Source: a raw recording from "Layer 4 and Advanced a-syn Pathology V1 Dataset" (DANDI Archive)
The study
Alpha-synuclein preformed fibrils, which seed Lewy-like aggregates, were injected into mouse primary visual cortex (V1), and neuronal calcium was later imaged there in vivo. The Thy1-jRGECO1a mice cover the late stage, 11-13 months after injection. The files do not say whether this mouse received fibrils or was a control.

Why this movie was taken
It is one of many spontaneous or visual-stimulation runs collected to follow V1 activity; this is a spontaneous run at 13 months, and no stimulus is recorded. Two-photon imaging of jRGECO1a, a red calcium indicator in excitatory neurons that brightens when they fire; it does not label aggregates. Left: fluorescence, fixed contrast. Right: dF/F in the same field, against each pixel's 30th percentile in the clip, black 0% to white +32%; fine speckle is noise and embossed edges are tissue motion. Raw rate 10 frames/s, 4 averaged per movie frame (0.4 s apart), 150 frames, 0-59.6 s, an excerpt (raw frames 811-1410 of 3005). Rigidly aligned (largest shift 5 px), smoothed in time and space; bleaching not corrected. Scale not recorded; orientation may be rotated or mirrored.

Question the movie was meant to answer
What spontaneous calcium activity, if any, occurs in this field, where and when, and how can it be told from noise or tissue motion?

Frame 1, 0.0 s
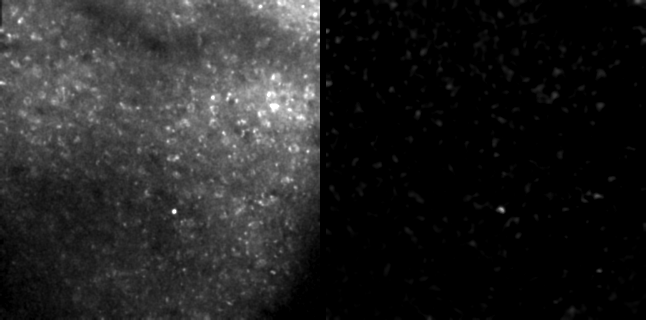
The tissue is visual cortex in a living mouse, where excitatory neurons carry jRGECO1a under the Thy1 promoter. When such a neuron fires, voltage-gated channels admit calcium, the indicator binds it and brightens, then dims as pumps and buffers clear the ion. In other Thy1-jRGECO1a mice, visual responses fell by half within about 0.1 to 0.2 s [PMC6181368]; the averaging here spreads even a brief burst over about a second, so longer signals suggest continued spiking. With no stimulus recorded, firing should come from ongoing input, recurrent excitation and behavioural state. In other work, fibril seeding raised spontaneous activity in somatosensory cortex [PMC8643497], but this animal's treatment is unknown and aggregates are not labelled.

Many cell bodies appear as small rings, because the indicator is kept out of the nucleus. Finer puncta may be processes, out-of-plane cells or indicator trapped in lysosomes, which is bright but poorly responsive [PMC4846379]. The dark band near one edge is probably the shadow of a surface vessel. Uneven resting brightness does not rank cells by activity.

At this moment the population is mostly quiet: the dF/F map holds faint scattered speckle, with no coordinated event. The strongest signal lies on, and slightly to one side of, an intensely bright compact body, so a small tissue shift could produce it. A weaker spot nearer the field's flank is also unproven; a real transient should fill a soma and decay in place.

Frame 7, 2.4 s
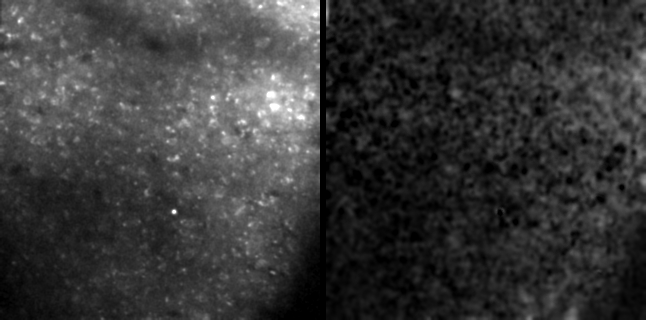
The cortex leaves its quiet state through a broad, diffuse brightening that starts around 1.6 s, jumps at 2.0 s and is strongest toward the flank with the brightest somata. A shared rise in calcium across the neuropil, the mesh of dendrites and axons between the cell bodies, could produce this. In other awake-mouse recordings, such synchronous input often accompanies arousal or movement.

The tissue also moves, however. By 2.4 s many somata look softer, and dark holes in the dF/F map show small structures losing signal while their surroundings gain it. One bright ring now looks filled, as expected if the focal plane slid through the cell, although firing could contribute. Rigid alignment cannot correct such axial motion, so neuropil activation is plausible but unproven.

The compact bright body's earlier signal fades, then becomes a dark spot with a thin rim, favouring displacement over firing. Near the lower flank, a small patch brightens at 1.6 s, before the main rise, but its diffuse form does not identify a soma.

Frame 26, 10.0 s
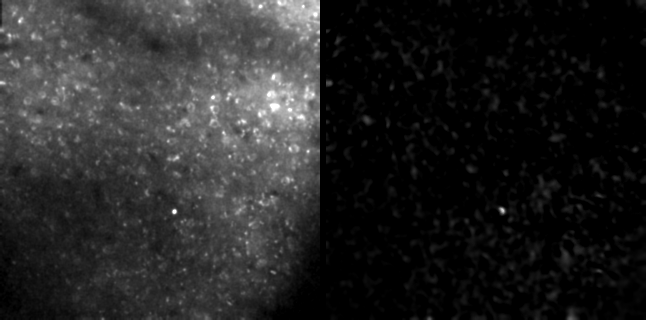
Individual neurons now appear to fire as the first broad rise peaks near 3.2 s and drains away by 4.4 s. Around 3.2 s one soma on the flank opposite the brightest cells stands out sharply and is gone by 4.8 s. Near the lower flank a small group lights up, and its outermost cell stays active until about 5.6 s. A neuron near the middle of the upper field starts at 3.6 s, is strongest at 5.2 s and fades to a remnant by 6.4 s. With this fast indicator, several seconds of stationary signal suggest repeated or sustained spiking rather than one burst, and the cells do not share one time course.

The population is not silent meanwhile: a second diffuse rise builds at 5.2 to 5.6 s and is mostly gone by 6.4 s, probably shared input to the neuropil. A third peaks near the brightest somata at 8.8 s, with a focal spot inside it, and is gone by 10.0 s. The cell rings stay sharp and the tissue hardly shifts during this third rise, so neither displacement nor focus explains it well, and calcium loading of the neuropil is well supported. The map is now almost silent; the compact bright body's lopsided signal persists unchanged, as a small fixed offset would produce.

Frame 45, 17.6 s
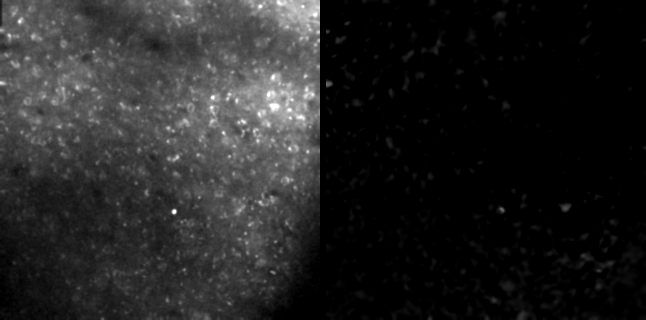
The cortex keeps switching between near silence and brief, weak shared activations. One diffuse rise peaks at 11.2 to 11.6 s and is gone by 12.8 s; another peaks at 14.0 to 14.4 s toward the brightest somata and is gone by 15.2 s. Through both, the tissue stays nearly still and the rings stay sharp, which favours synchronous neuropil input. A third spans most of the field at 16.4 s and collapses by 17.2 s; here the rings soften slightly and the compact body's signal becomes a thin arc, so a small shift or focus change could contribute.

Different neurons probably join each episode. At 16.4 s, two soma-sized spots, one on each side of the field, exceed the diffuse rise and are gone by 17.6 s, fitting short spike bursts. The best candidate now lies beside the compact body, toward the brighter flank: the same site brightened at 13.2 to 13.6 s, was quiet at 15.2 and 16.4 s, and is active again while its surroundings are silent. Repeated firing by one cell is likely, since random noise would rarely return to one spot.

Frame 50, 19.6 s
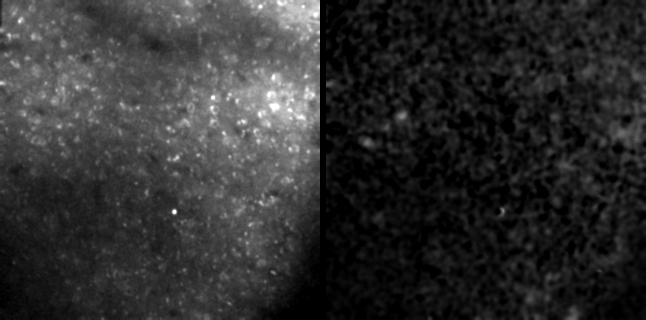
The cortex enters another shared episode, and this time a few sites become active before it. The neuron beside the compact body first finishes its transient, dimmer at 18.0 s and lost in the speckle by 18.4 s, as expected when spiking stops and pumps clear calcium. The wider population stays quiet until 19.2 s, but two diffuse patches near the lower flank brighten from 18.8 s and persist, perhaps local neuropil or out-of-focus cells.

On the opposite side, a soma-sized spot appears at 19.2 s and strengthens at 19.6 s, when a second joins nearby. Both are compact and stationary, so these are probably firing neurons, though their decay is not yet seen.

Between 19.2 and 19.6 s a weak rise spreads across most of the field, strongest near the brightest somata. Many rings soften, dark holes appear and the compact body's signal narrows to a crescent, so movement contributes. Arousal or movement could drive both neuropil input and tissue displacement; these frames cannot separate them.

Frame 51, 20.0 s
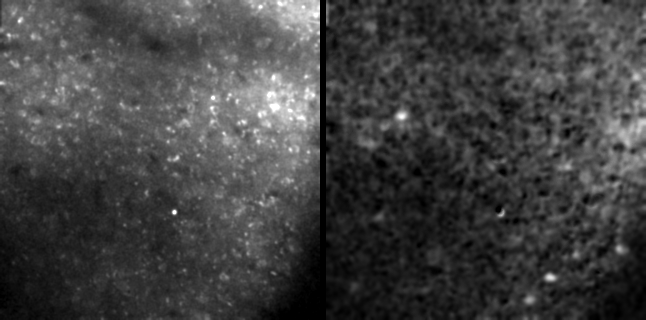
The shared episode now surges: within 0.4 s dF/F rises across nearly the whole field, most near the brightest somata and least in the dim lower region opposite. The simplest reading is a synchronous volley of input loading calcium into the neuropil. The cells are slightly soft but no softer than at 19.6 s, so a further focus change explains this surge poorly. The tissue is shifting sideways, most on the bright and lower flanks, since the compact body's crescent has swung to another side and dark holes remain.

Individual neurons probably fire within this volley. Opposite the bright flank, the spot that joined second, at 19.6 s, strengthens sharply, on the same soma that brightened at 3.2 s; its neighbour, active first, sinks into the general rise, so they do not share a time course. Near the lower flank, a compact spot appears abruptly on a cell that also brightens in raw fluorescence, and the outermost cell there, active earlier at 3.2 to 5.6 s, joins again. One of the two earlier diffuse patches sharpens into a soma-sized spot; the other fades. Decay is still needed to confirm these transients.

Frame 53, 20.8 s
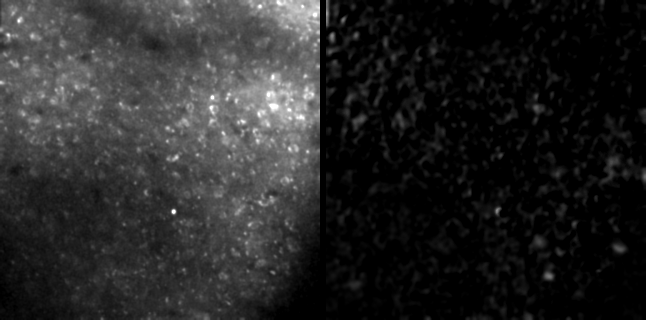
The shared volley ends quickly. The diffuse signal roughly halves by 20.4 s and is almost gone by 20.8 s, lingering longest near the brightest somata. Synchronous input has probably stopped, letting pumps and buffers clear calcium from the neuropil; this pace is within the indicator's reach. The rings look no crisper at 20.4 s, although the signal has already halved, so returning focus does not explain that drop; they sharpen a little by 20.8 s and may contribute to the rest.

The individual neurons clear calcium on their own schedules, which supports firing. The soma opposite the bright flank dims by 20.4 s and no longer stands out at 20.8 s. The inner cell near the lower flank stays bright through 20.4 s, then weakens but outlasts the neuropil, and the outer cell nearer the edge persists with little change, suggesting continued spiking. The sharpened patch below them fades. A faint new patch nearby has only one frame of support.

The compact body's crescent has flipped sides, so the tissue is still shifting.

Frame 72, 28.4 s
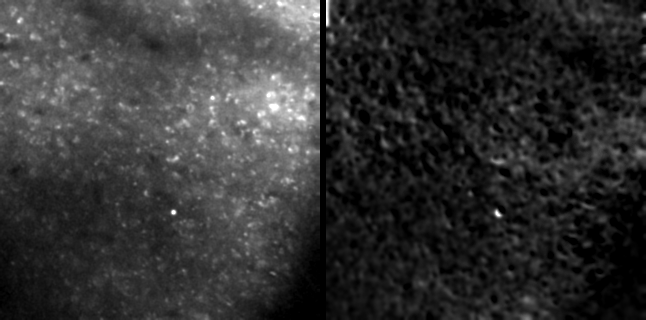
The cortex falls nearly silent, then passes through two shared rises, the second with obvious tissue motion. Near the lower flank, the inner cell that outlasted the volley is quiet by 22.0 s, while its outer neighbour is dimmer, as expected when calcium is cleared. Other sites follow their own schedules: one soma-sized spot beside the bright flank peaks around 21.6 s, and another on the lower flank peaks at 23.2 s. Both are gone at 24.8 s, so these are probably brief spike bursts. The diffuse rise around them peaks at 23.6 s toward the bright flank and has gone by 24.8 s; the tissue stays still and the rings sharp, so shared synaptic input is the better explanation.

A diffuse patch at the lower edge is already active in the silence and strengthens by 26.0 s, perhaps from local neuropil. By then a wider rise favours the bright flank. From 26.4 s, paired bright and dark edges spread and the compact body's arc flips sides. The inner lower cell brightens again at 27.2 s, but within moving tissue. By 28.4 s the rings are soft and dark holes have multiplied, so the remaining rise is weak evidence of firing.

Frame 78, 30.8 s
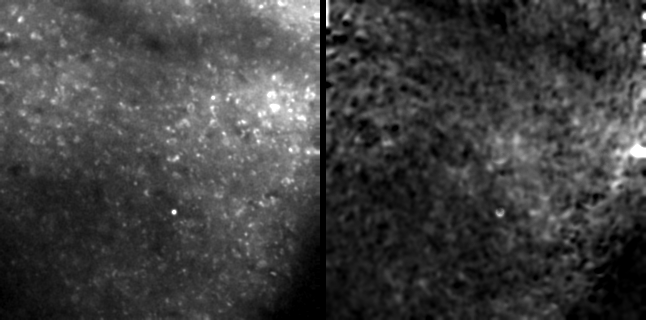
The cortex probably goes through a slower shared activation here while the tissue deforms around it. From 28.8 s a diffuse rise builds over about a second toward the bright flank and is still present at 30.8 s, unlike the abrupt volley at 20.0 s. The rings are softest around 30.0 s but much crisper by 30.8 s, while the diffuse signal stays at its peak. Sustained synaptic input loading calcium into the neuropil is therefore plausible, and defocus alone explains the later part poorly.

The brightest signal is not convincing firing. It appears at the very border of the bright flank at 30.0 s and extends inward by 30.8 s. Alignment has shifted the field here and filled the outermost strip by stretching edge pixels, so a bright point at the true edge becomes a streak. Embossing is strong on both flanks but weak centrally, suggesting uneven tissue stretch or rotation that rigid alignment cannot remove. The compact body's crescent becomes a ring, consistent with blur or defocus.

Small spots above that body from 30.4 s may be neurons firing; their decay is not yet seen. The patch at the lower edge fades.

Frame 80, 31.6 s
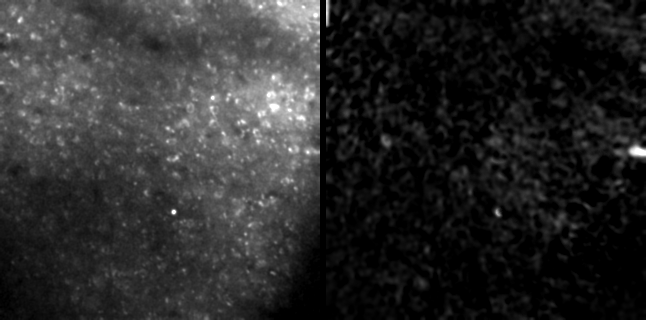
The shared activation ends abruptly. It is still strong toward the bright flank at 31.2 s, then nearly gone by 31.6 s. Input has probably stopped and calcium been cleared, which this fast indicator can show within one step. Cell sharpness does not change over that step and the tissue eases back only slightly, so refocusing or displacement accounts for little of the drop; the dark holes vanish mainly because the surroundings no longer stand above them. The spots above the compact body sink with the surrounding neuropil, leaving little evidence that they were separate firing cells.

Two other sites behave more like neurons. On the flank opposite the bright one, a soma-sized spot strengthens at 31.2 s and dims at 31.6 s but outlasts its surroundings; it lies on the same soma that brightened at 16.4 s, so this neuron has probably fired again. A weaker spot near the lower edge also persists.

The border signal survives as a compact streak, but it lies in and beside the strip filled by alignment and smoothed across frames, so its firing remains unproven. The compact body still shows a crescent.

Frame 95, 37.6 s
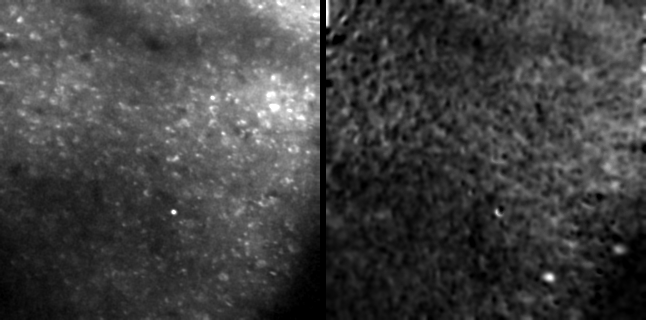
The cortex rests, passes through one brief shared activation and then enters a larger one. The streak at the bright border is down to a trace by 32.8 s. A diffuse rise peaks at 34.0 s, favouring the bright flank, and is largely gone by 34.8 s. Rings stay fairly sharp through it, so shared neuropil input is plausible, though fine texture that changes direction shows that the tissue was also shifting. A soma-sized spot near the lower edge stands out at 35.6 s and is lost by 36.8 s, perhaps one brief burst.

A weak diffuse rise at 36.8 s grows by 37.6 s, favouring the bright flank. Synchronous input to the neuropil is plausible, but rings soften and dark holes return, so a focus change probably contributes.

Two compact spots on the lower flank exceed this rise, the inner one from 37.2 s and the outer one at 37.6 s. They lie on the same two cells that were active at 20.0 s, and one coincides with a soma now visible in raw fluorescence. They are probably neurons firing again, though a cell moving into focus could look similar and their decay is not yet seen.

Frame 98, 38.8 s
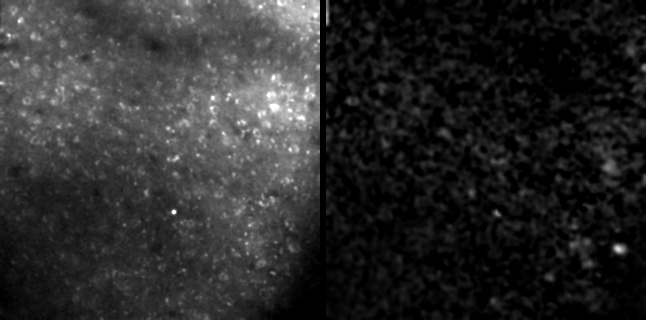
The shared activation peaks and collapses within about a second, while several neurons clear calcium on their own schedules. The diffuse signal is strongest toward the bright flank at 38.0 s, weaker at 38.4 s and almost gone at 38.8 s. The rings were already sharpening as the signal climbed from 37.6 to 38.0 s, which is hard to explain by defocus, so neuropil calcium is the better reading. They sharpen only slightly more during the fall, so loss of synchronous input probably explains most of it.

The two spots on the lower flank now have the decay that was missing, strengthening the case for firing. The inner cell is still at its peak at 38.0 s, dims by 38.4 s and is only a trace at 38.8 s. The cell nearer the edge brightens at 38.0 s, stays strong at 38.4 s and still stands out against the silent neuropil; later or longer spiking could explain this, and a common focus change fits less well.

A broader spot below the brightest somata emerges at 38.0 s and fades more slowly than its surroundings, probably an active soma slightly out of focus. Weaker patches between it and the lower cells also linger.

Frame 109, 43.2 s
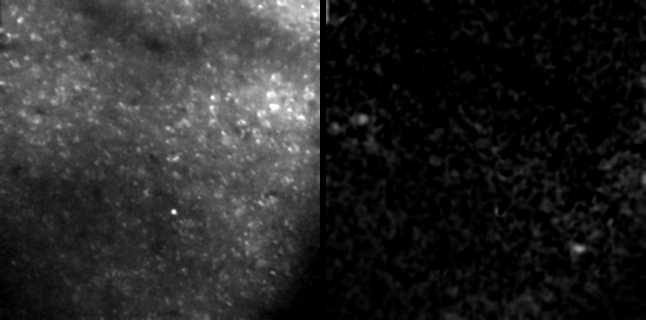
The cortex reactivates weakly, then falls quiet while a few cells keep their own schedules. A diffuse rise at 39.6 to 40.4 s favours the bright flank while rings stay fairly crisp, so renewed neuropil input is plausible; it wanes unevenly and is gone by 42.4 s. The broad source below the brightest somata strengthens with it, then fades by 42.4 s, probably an out-of-focus cell or local neuropil.

On the lower flank, the outer cell weakens gradually and is lost by 41.6 s, completing its decay. Two inner spots peak around 40.0 to 40.4 s and have almost gone by 41.6 s, fitting short bursts.

A compact structure high on the bright border stays intense from 39.6 to 42.4 s and is lost by 43.2 s. It falls steeply between 42.4 and 42.8 s with no matching shift of the tissue and without stretched edge pixels, so sliding in explains it poorly. A cell or process cut off by the border and firing for seconds is the better guess, but only part of it is visible.

At 43.2 s, spots appear on the opposite flank and near the earlier inner lower cell. They may be new firing, but somata now look smeared, so decay is needed.

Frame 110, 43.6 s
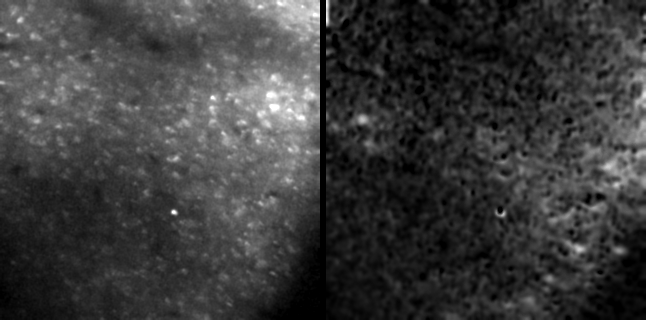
The cortex jumps into another shared episode within 0.4 s, and tissue movement arrives with it. dF/F lifts across most of the field, most toward the bright flank, including the smooth areas between somata. A synchronous volley loading calcium into the neuropil would do this. However, the compact body turns into a dark core with a bright lower rim, and several structures near it show the same pairing, so the tissue has shifted in a common direction. The somata are softer than at any earlier time, so a focus change could supply part of the diffuse rise.

Two sites that were active before the rise hold their place through it: the soma-sized spot on the opposite flank, and a lower-flank spot that lies nearer the brightest somata than the inner cell active at 37.6 s. Starting in near silence and staying put while the tissue moves favours firing, though decay is still needed. A second spot near the opposite edge has sunk into the background. The two lower-flank cells from 37.6 s begin to brighten only with the movement, so here they are weaker candidates.

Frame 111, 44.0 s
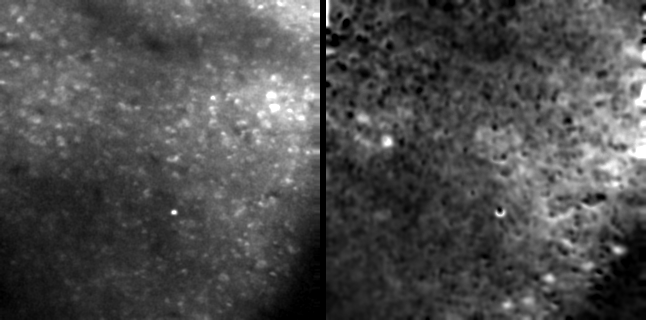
The shared activation keeps building: dF/F rises again over nearly the whole field, most toward the bright flank, and the smooth regions between somata brighten too. The compact body's dark core and lower rim, and the somata's softness, barely change meanwhile. Focus has roughly held while the diffuse signal nearly doubled, which favours synchronous input loading calcium into the neuropil over this step. Dark holes deepen in the far upper corner, so the deformation is uneven.

Individual sites diverge. On the opposite flank, the earlier spot holds as a compact soma-sized one appears abruptly nearby, on the neuron that was active at 16.4 and 31.2 s. On the lower flank, the outer and inner cells that fired together at 37.6 s both strengthen, with further spots below them, while the site active at 43.2 s sinks into the background within 0.4 s; a short burst or loss of focus could explain that. The intense signal at the bright border is not evidence of firing, because alignment has filled that strip with stretched edge pixels.

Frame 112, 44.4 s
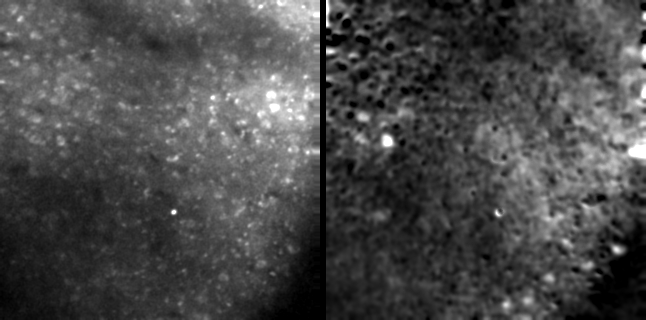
The shared activation stops growing and starts to wane near the bright flank, while much of the neuropil elsewhere holds its raised signal. The movement eases in the centre over the same 0.4 s: the compact body's dark core and rim shrink and the somata sharpen. Because most of the diffuse rise outlasts that easing, calcium loading by synchronous input remains the better explanation for it, although focus has not fully recovered. The far upper corner still deforms, with large dark holes beside bright edges.

On the opposite flank, the soma-sized spot strengthens in place for a second frame as the general rise levels off, so that neuron is probably still spiking; the spot near it that preceded the episode also stays active. On the lower flank, the outer cell and its inward neighbour hold, while the inner cell dims slightly, perhaps an early decay.

At the bright border, the broad signal shrinks to a few patches, one still intense. The outermost strip there is now entirely stretched edge pixels, so these patches do not report firing.

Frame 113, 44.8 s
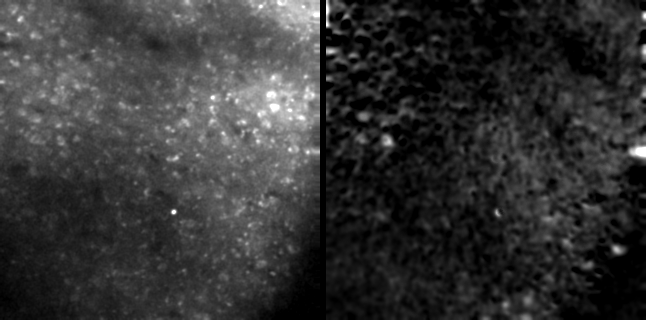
The shared activation collapses across nearly the whole field within 0.4 s, leaving only a weak, uneven residue toward the bright flank. Synchronous input has probably stopped, so pumps and buffers are clearing calcium from the neuropil. Displacement has not resolved in step: the compact body keeps its crescent, the far upper corner still shows widespread dark holes, and the somata sharpen only slightly. A return to position or focus therefore explains little of this drop. Its speed is compatible with calcium, because Thy1-jRGECO1a signals elsewhere fell by half within about 0.2 s [PMC6181368].

The soma-sized spot on the opposite flank dims but still exceeds its surroundings, supplying the decay that was missing and supporting a short spike burst. On the lower flank, the outer cell weakens only modestly and its inward neighbour a little, while the inner cell fades further, so these cells probably stopped firing at different times.

At the bright border, one patch stays intense as the others shrink; it lies beside the strip filled by alignment and remains weak evidence.

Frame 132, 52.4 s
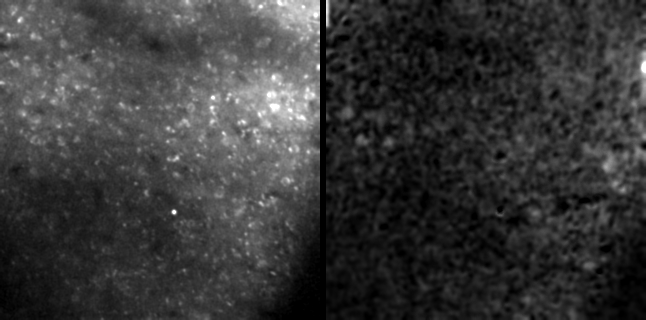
The cortex falls silent, then begins another shared activation. By 46.0 s the neuropil's residual signal is gone, and the soma on the opposite flank and the outer cell on the lower flank have completed their decay, strengthening the case that both fired. The border patch vanishes too as the stretched edge strip clears, so it was probably an alignment artefact.

A faint, broad rise peaks at 47.6 s and is gone by 48.4 s. One soma-sized spot in the upper part of the opposite flank appears at 48.8 s against near silence, peaks at 49.2 s and is gone by 50.0 s, probably one neuron's brief burst.

By 52.4 s dF/F is raised over most of the field, favouring the bright flank. Synchronous neuropil input is plausible, but rings soften moderately and the lower flank shifts, so movement contributes. A patch low on the bright flank was already active at 51.6 s. Weak spots return at two opposite-flank sites, one the soma of 44.4 s, and at the outer cell's inward neighbour, so some of the same neurons may be rejoining. The compact structure high on the bright border, seen earlier at 39.6 to 42.4 s, brightens again from 48.8 s, much of the time in a silent field, so local activity is likely.

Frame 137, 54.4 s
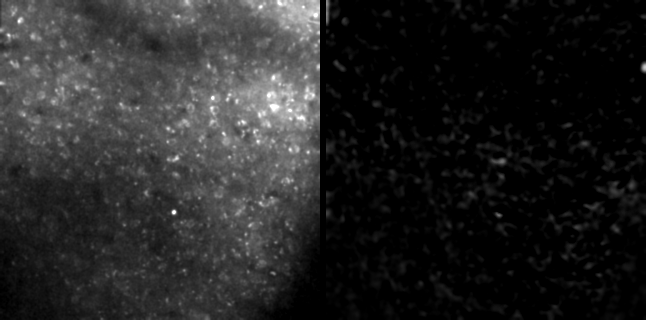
The shared activation ends in stages, probably as synchronous input wanes and the neuropil clears its calcium. The diffuse signal eases at 52.8 s, falls sharply by 53.2 s, levels off toward the bright flank through 53.6 s and is almost gone at 54.4 s. Rings sharpen a little and dark holes fade at the first drop, so a focus change may explain part of it.

On the opposite flank, the outer of two neighbouring spots is lost by 53.2 s, but the inner one, the soma of 44.4 s, still stands out at 53.6 s and is gone at 54.4 s, fitting a neuron with later or longer spiking. The lower-flank spot fades gradually, also consistent with calcium clearance. A patch beside the brightest somata peaks at 53.6 s, perhaps a brief response.

Above the compact body, a dark spot with a lower rim becomes a bright streak, favouring displacement over firing. The border structure stays intense as the neuropil falls, peaks near 54.0 s and dims only at 54.4 s. Its schedule differs from both the neuropil and the tissue shift, so independent activity is likely, though only part of it is in view.

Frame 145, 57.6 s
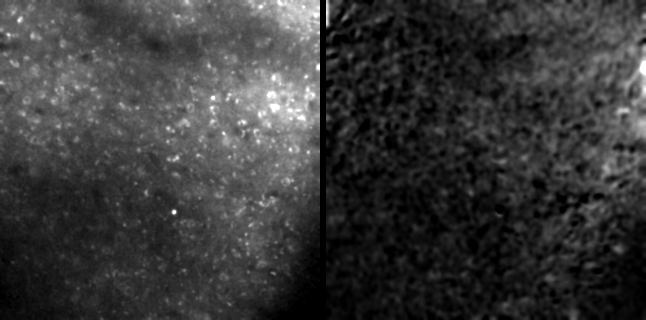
The cortex rests for about two seconds, then enters another shared activation. From 54.8 to 56.8 s the neuropil stays near baseline, so synchronous input is probably weak. The streak above the compact body persists through this silence, on an already bright structure and with little change, which suits a small residual displacement better than a firing burst.

A weak rise at 57.2 s becomes a broad one by 57.6 s, strongest toward the bright flank and including the smooth regions between somata. Rings stay fairly crisp, so a renewed volley loading calcium into the neuropil is likely, although dark holes and a thin rim on the compact body show that some movement contributes.

The border structure fades almost completely by 56.4 s, then returns at the same site at 57.2 s. The flank hardly moves between 56.8 and 57.2 s, so displacement explains this return poorly and repeated activity of a cell cut off by the border is likely. A compact spot just inward and weaker ones on the lower flank, including the outer cell's site, may be neurons joining, but their decay is not yet seen.

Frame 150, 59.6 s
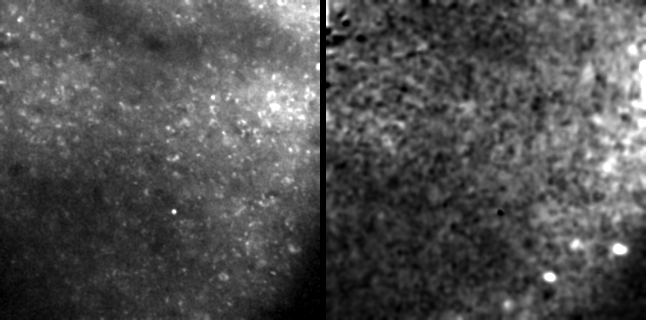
The cortex passes through one shared activation and starts a stronger one as the clip ends. The first favours the bright flank, peaks at 58.0 s and falls by roughly half by 58.8 s without reaching silence; the rings soften only after its peak. At 59.6 s dF/F jumps across nearly the whole field within 0.4 s, including the smooth regions between somata. By then the rings are sharp again, so defocus is an unlikely cause and a synchronous volley loading calcium into the neuropil is the better explanation, among the best supported in the clip. The compact body turns dark without a clear bright rim, so a small shift remains.

On the lower flank, the outer cell brightens from 57.6 to 58.4 s, dips at 58.8 s, then strengthens at 59.2 s before the wider volley. The inner cell follows a similar course, and both coincide with somata visible in raw fluorescence at 59.6 s. They are the pair active at 20.0, 37.6 and 44.0 s. These neurons probably fire in both episodes, though their final decay is not recorded.

The border structure stays bright through the lull while the neuropil weakens, which supports activity of its own, but it is only partly in view.

